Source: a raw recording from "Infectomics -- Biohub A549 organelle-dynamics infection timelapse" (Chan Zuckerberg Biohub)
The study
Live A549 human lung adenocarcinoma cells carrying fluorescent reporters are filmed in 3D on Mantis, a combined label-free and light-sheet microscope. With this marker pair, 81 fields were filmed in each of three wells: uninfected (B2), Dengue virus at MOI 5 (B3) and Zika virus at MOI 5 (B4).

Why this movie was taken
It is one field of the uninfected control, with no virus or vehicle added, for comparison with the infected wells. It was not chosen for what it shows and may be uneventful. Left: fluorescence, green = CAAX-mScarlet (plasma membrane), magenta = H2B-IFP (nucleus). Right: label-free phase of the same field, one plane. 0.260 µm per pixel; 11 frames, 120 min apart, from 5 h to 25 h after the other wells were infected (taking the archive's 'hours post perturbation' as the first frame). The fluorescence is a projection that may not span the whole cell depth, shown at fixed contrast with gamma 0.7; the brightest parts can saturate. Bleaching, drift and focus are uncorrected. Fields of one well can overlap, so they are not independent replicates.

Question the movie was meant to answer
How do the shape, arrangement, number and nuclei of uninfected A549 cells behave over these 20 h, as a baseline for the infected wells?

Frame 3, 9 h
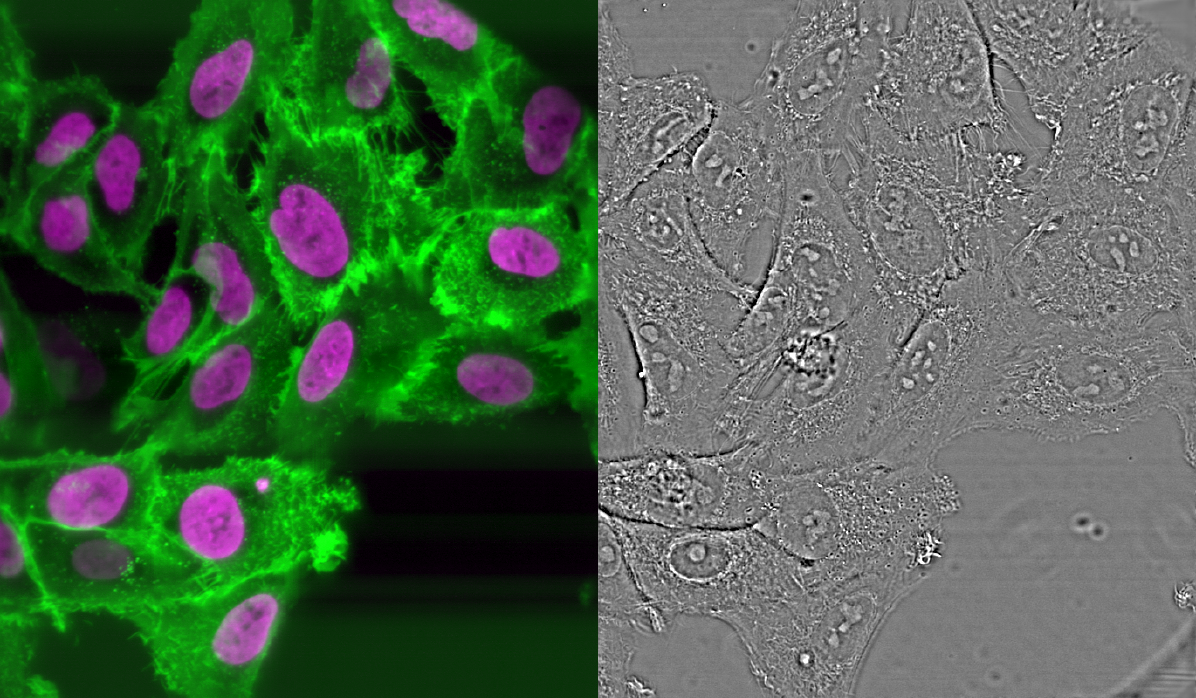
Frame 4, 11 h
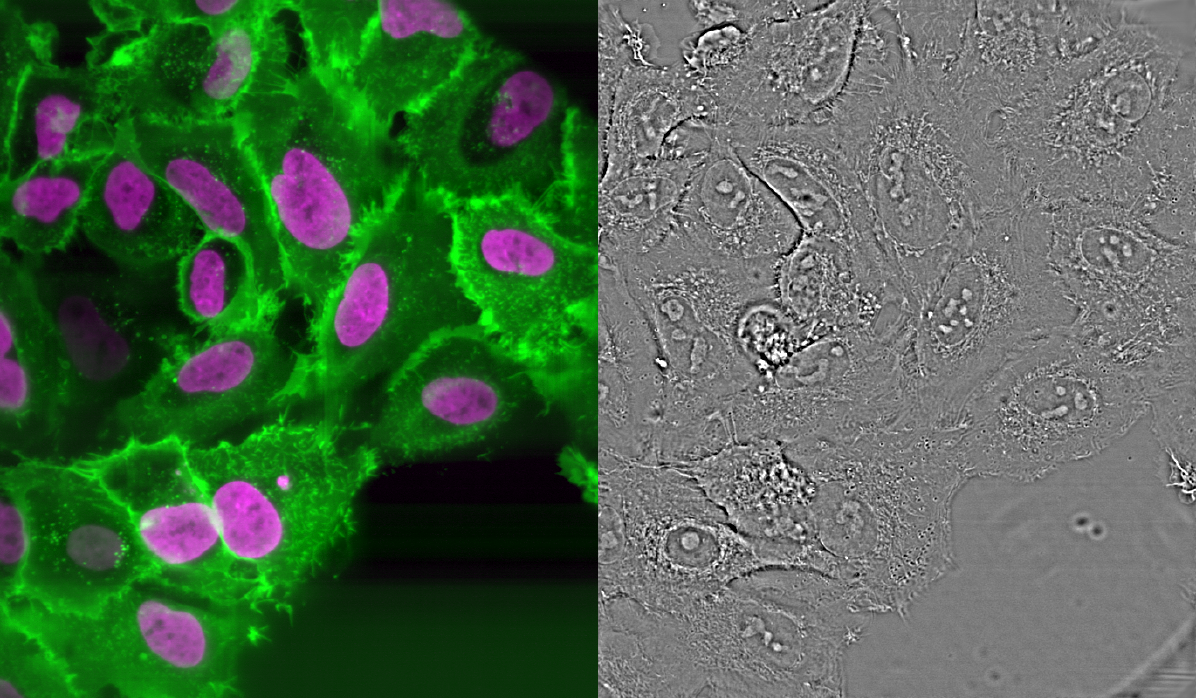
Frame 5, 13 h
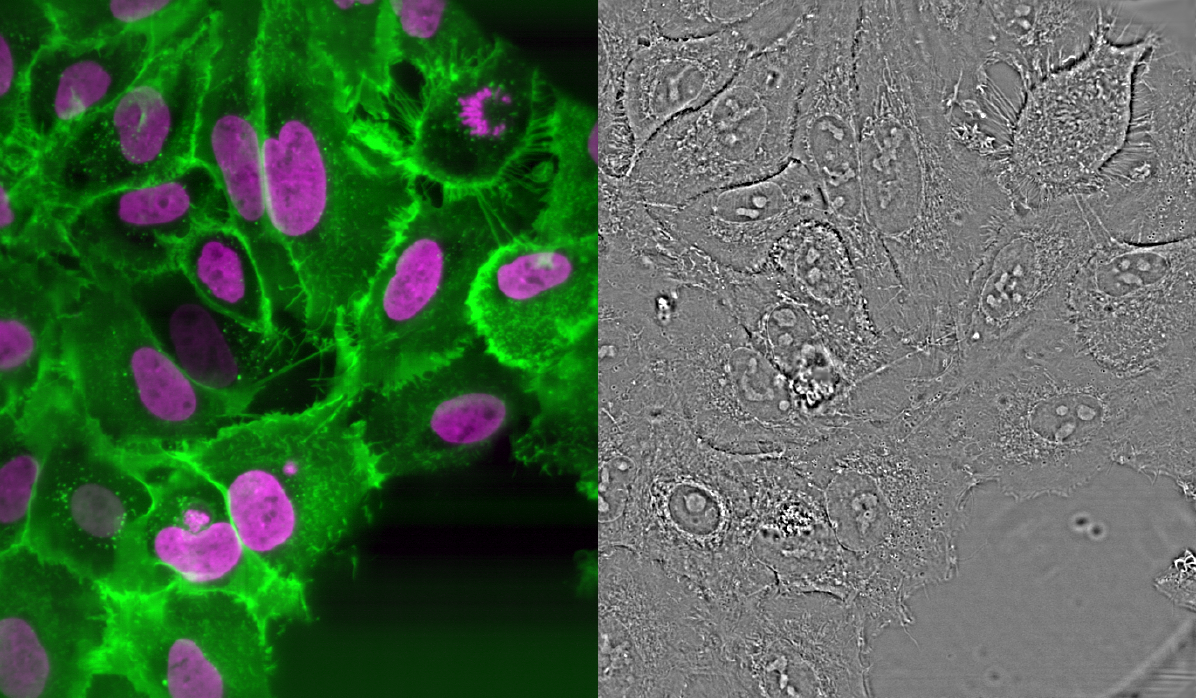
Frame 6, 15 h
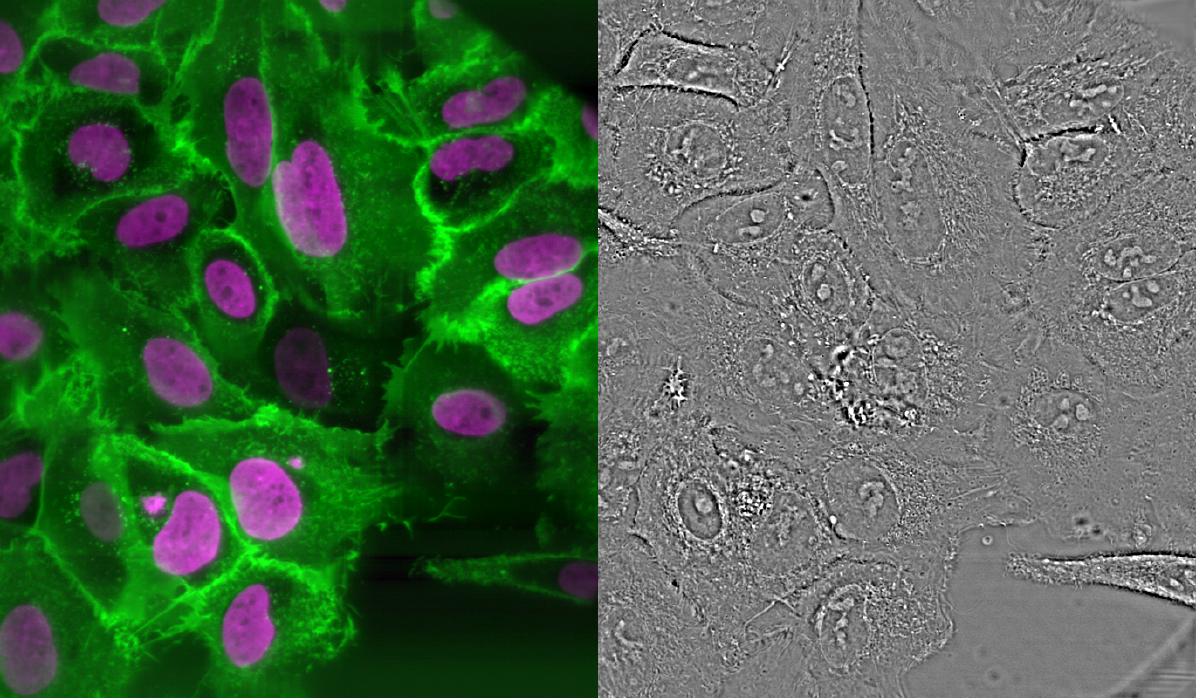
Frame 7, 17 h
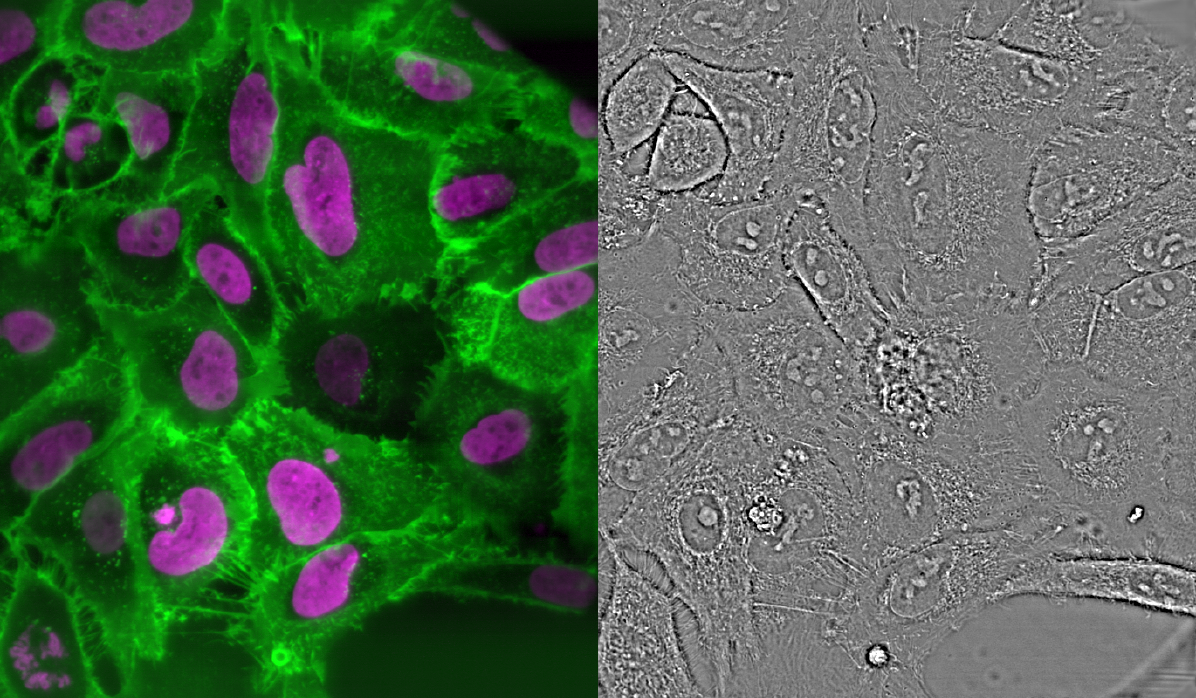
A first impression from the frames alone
Granular dead material appears to change host cell, so simple uptake by the cell beneath is doubtful. At 7-9 h the larger round body and then the granular cluster lie over the nucleus of a normally labelled cell. At 11 h the cluster lies between that nucleus and the incoming dim nucleus. From 13 h it sits beside the dim nucleus and then travels with that cell. The material moved less than the cells did, so it may have stayed on the surface until the dim cell collected it, or it may have passed between cells. This weakens the earlier reading that the first cell had engulfed it by 9 h. The lower cluster differs: it stays with one cell from 11 h and deforms its nucleus. The positions are seen; the host change is inferred, because cells overlap and phase is a single plane.

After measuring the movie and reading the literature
Dead-cell debris ends up with a second cell
In one event, a dead-cell remnant first seen over one lung cancer cell was later carried by a neighbour that crawled in; it probably rested on the first cell without being swallowed, but the images cannot prove that.

The deciding test cannot be run here: only the z-stack can say whether the dead material lay on, in or between cells. What follows is one event, 1 of the 2 clusters followed in this uninfected A549 field, with no clear second case in 4 non-overlapping movies.

What is seen is a change of company. At 5 and 7 h a round body lies over the nucleus of a normally labelled cell, N1 (64% and 82% overlap with bright nuclei). At 9 h it is a granular cluster at N1's edge, at 11 h it lies between N1 and a dim cell, D, at 13 h it is equally close to both nuclei, and at 17 h it is 12 µm from D and 25 µm from N1. It stays beside a dim nucleus to 25 h. Drift is at most 2 px. Field 007006 shows the same cluster, so it confirms the pixels without being a replicate.

The body did not simply wait for D. From 9 to 11 h it moved about 8 µm towards D while N1's nucleus moved 2.7 µm. At 5-7 h it appears as out-of-focus rings (61-62% radial variance, 9% at random places), and from 9 h as in-focus granules. N1's nucleus is not dented, whereas the lower cluster dents its host's nucleus and stays with it. The best reading is that the remnant rested on N1 and was collected by D between 9 and 13 h, about 65%. Capture by a protrusion and enclosure by D are inferred.

Several measurements do not help or go against this. CAAX is raised at the body at 7 and 9 h, which could be N1 membrane around it. The absent CAAX ring means little, since the same score detects the lower cluster in only 2 of 6 frames. The share of the cluster in D's dark territory rises from 0 to 27-68%, but randomly shifted masks do about as well. The dark CAAX reading of the round part at 11 h fits D's territory, though N1's nuclear area is nearly as dark.

Projection and single-plane phase cannot produce the change of neighbour, but can mislead about 'on' versus 'in', and 2 h steps hide the handover. Transfer of ingested material from N1 stays possible, about 10%.

No paper accompanies the record. The nearest opened paper, PMC3312890, shows astrocytes gathering corpses, one of them first held by a neuron. What is left as new is a single such event between living A549 cells.

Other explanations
1. N1 enclosed or part-enclosed the body and passed all or part of it to D (transfer). For: raised CAAX at the body at 7 and 9 h; granular and in focus at 9 h; CAAX-bright spots in the 11 h tail on N1's border. Against: rings at 5-7 h, undented nucleus, only 31% over bright nuclei at 9 h, 9% at 11 h. About 10%.

2. D's thin lamella already held it at 9 h. For: D's territory lies close on the left and is hard to see. Against: 0% of the cluster in D's measurable domain at 9 h, N1's bright fingers over the gap. About 12%.

3. The 9 h and 13 h clusters are different material. For: 2 h gaps; the 11 h object has a rounded part as well as granules. Against: one prominent cluster per frame and none left behind. About 6%.

4. D only drags it on its surface. Not excluded; included in the 65%, because D's enclosure is untested.

5. Drift or misregistration: excluded (nucleoli lie inside nuclei in the overlays).

Undecided remainder about 7%.

Could the processing have made it? Projection, single-plane phase and excerpting cannot create the change of neighbour, which follows from lateral positions. They can create the impression of 'on' or 'in' a cell: the projection may miss membrane above the imaged depth, hiding a ring at 5-7 h, and 2D overlap cannot separate stacked cells. The 2 h interval hides the handover itself.

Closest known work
Nearest: PMC3312890 (passages opened): time-lapse of injured neural cultures. Astrocyte processes adhere to free-floating corpses, drag them to the cell body and ingest them; its Video S5 legend has a neuron first adhering to and pulling a dead cell, and a nearby astrocyte later collecting both corpses. Same: dead material held by one cell is collected by another non-professional phagocyte. Differs: brain cells, injury, the first holder dies, astrocytes do not migrate. Left as new: a single event of this kind in uninfected A549 cells, in which the first cell lives and the collector crawls in.

PMC13522565 (passages opened): zebrafish epithelial cells take up apoptotic targets with cups and push them with epithelial arms; it credits Hoijman 2021 (Nature), which I did not open. Differs: embryo, pushing not collection.

PMC6746390 (passages opened): neutrophils pass engulfed fungal spores to macrophages by tethered contact. It is the form of rival 1. Differs: leukocytes, spores, shown prior uptake.

PMC6796833 (passages opened): NIH3T3 cells engulf dying peers. PMC7448217 (passages opened): airway epithelial cells engulf apoptotic cells, by flow cytometry. PMC6695441 (opened, word search had no match; abstract read): 21 of 21 normal tissue cell lines phagocytose. None of the passages read reports a change of host.

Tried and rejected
Drift as the cause: at most 2 px.

Fixed-threshold tracking alone merged nuclei and clusters, so the cluster was re-segmented around hand-placed seeds and the move checked over 12 settings, which lowered the 9-11 h move from about 10 to about 8 µm.

Share in D's domain as proof of host: rejected. It depends on the cut-off (0.32-0.49 at 11 h; at cut-off 15 the domain spills over at 15 and 17 h), and shifted masks score similarly.

CAAX ring score as proof of non-enclosure by N1: too weak, 2 of 6 lower-cluster frames detected. A first version returned no output.

Division of D between 17 and 19 h: two similar dim nuclei appear, but summed H2B does not halve; undecided.

Other host changes: clusters in 002003 (23-25 h), 005008 (11-15 h) and B3 006000 (21-25 h) could not be assigned to successive hosts.

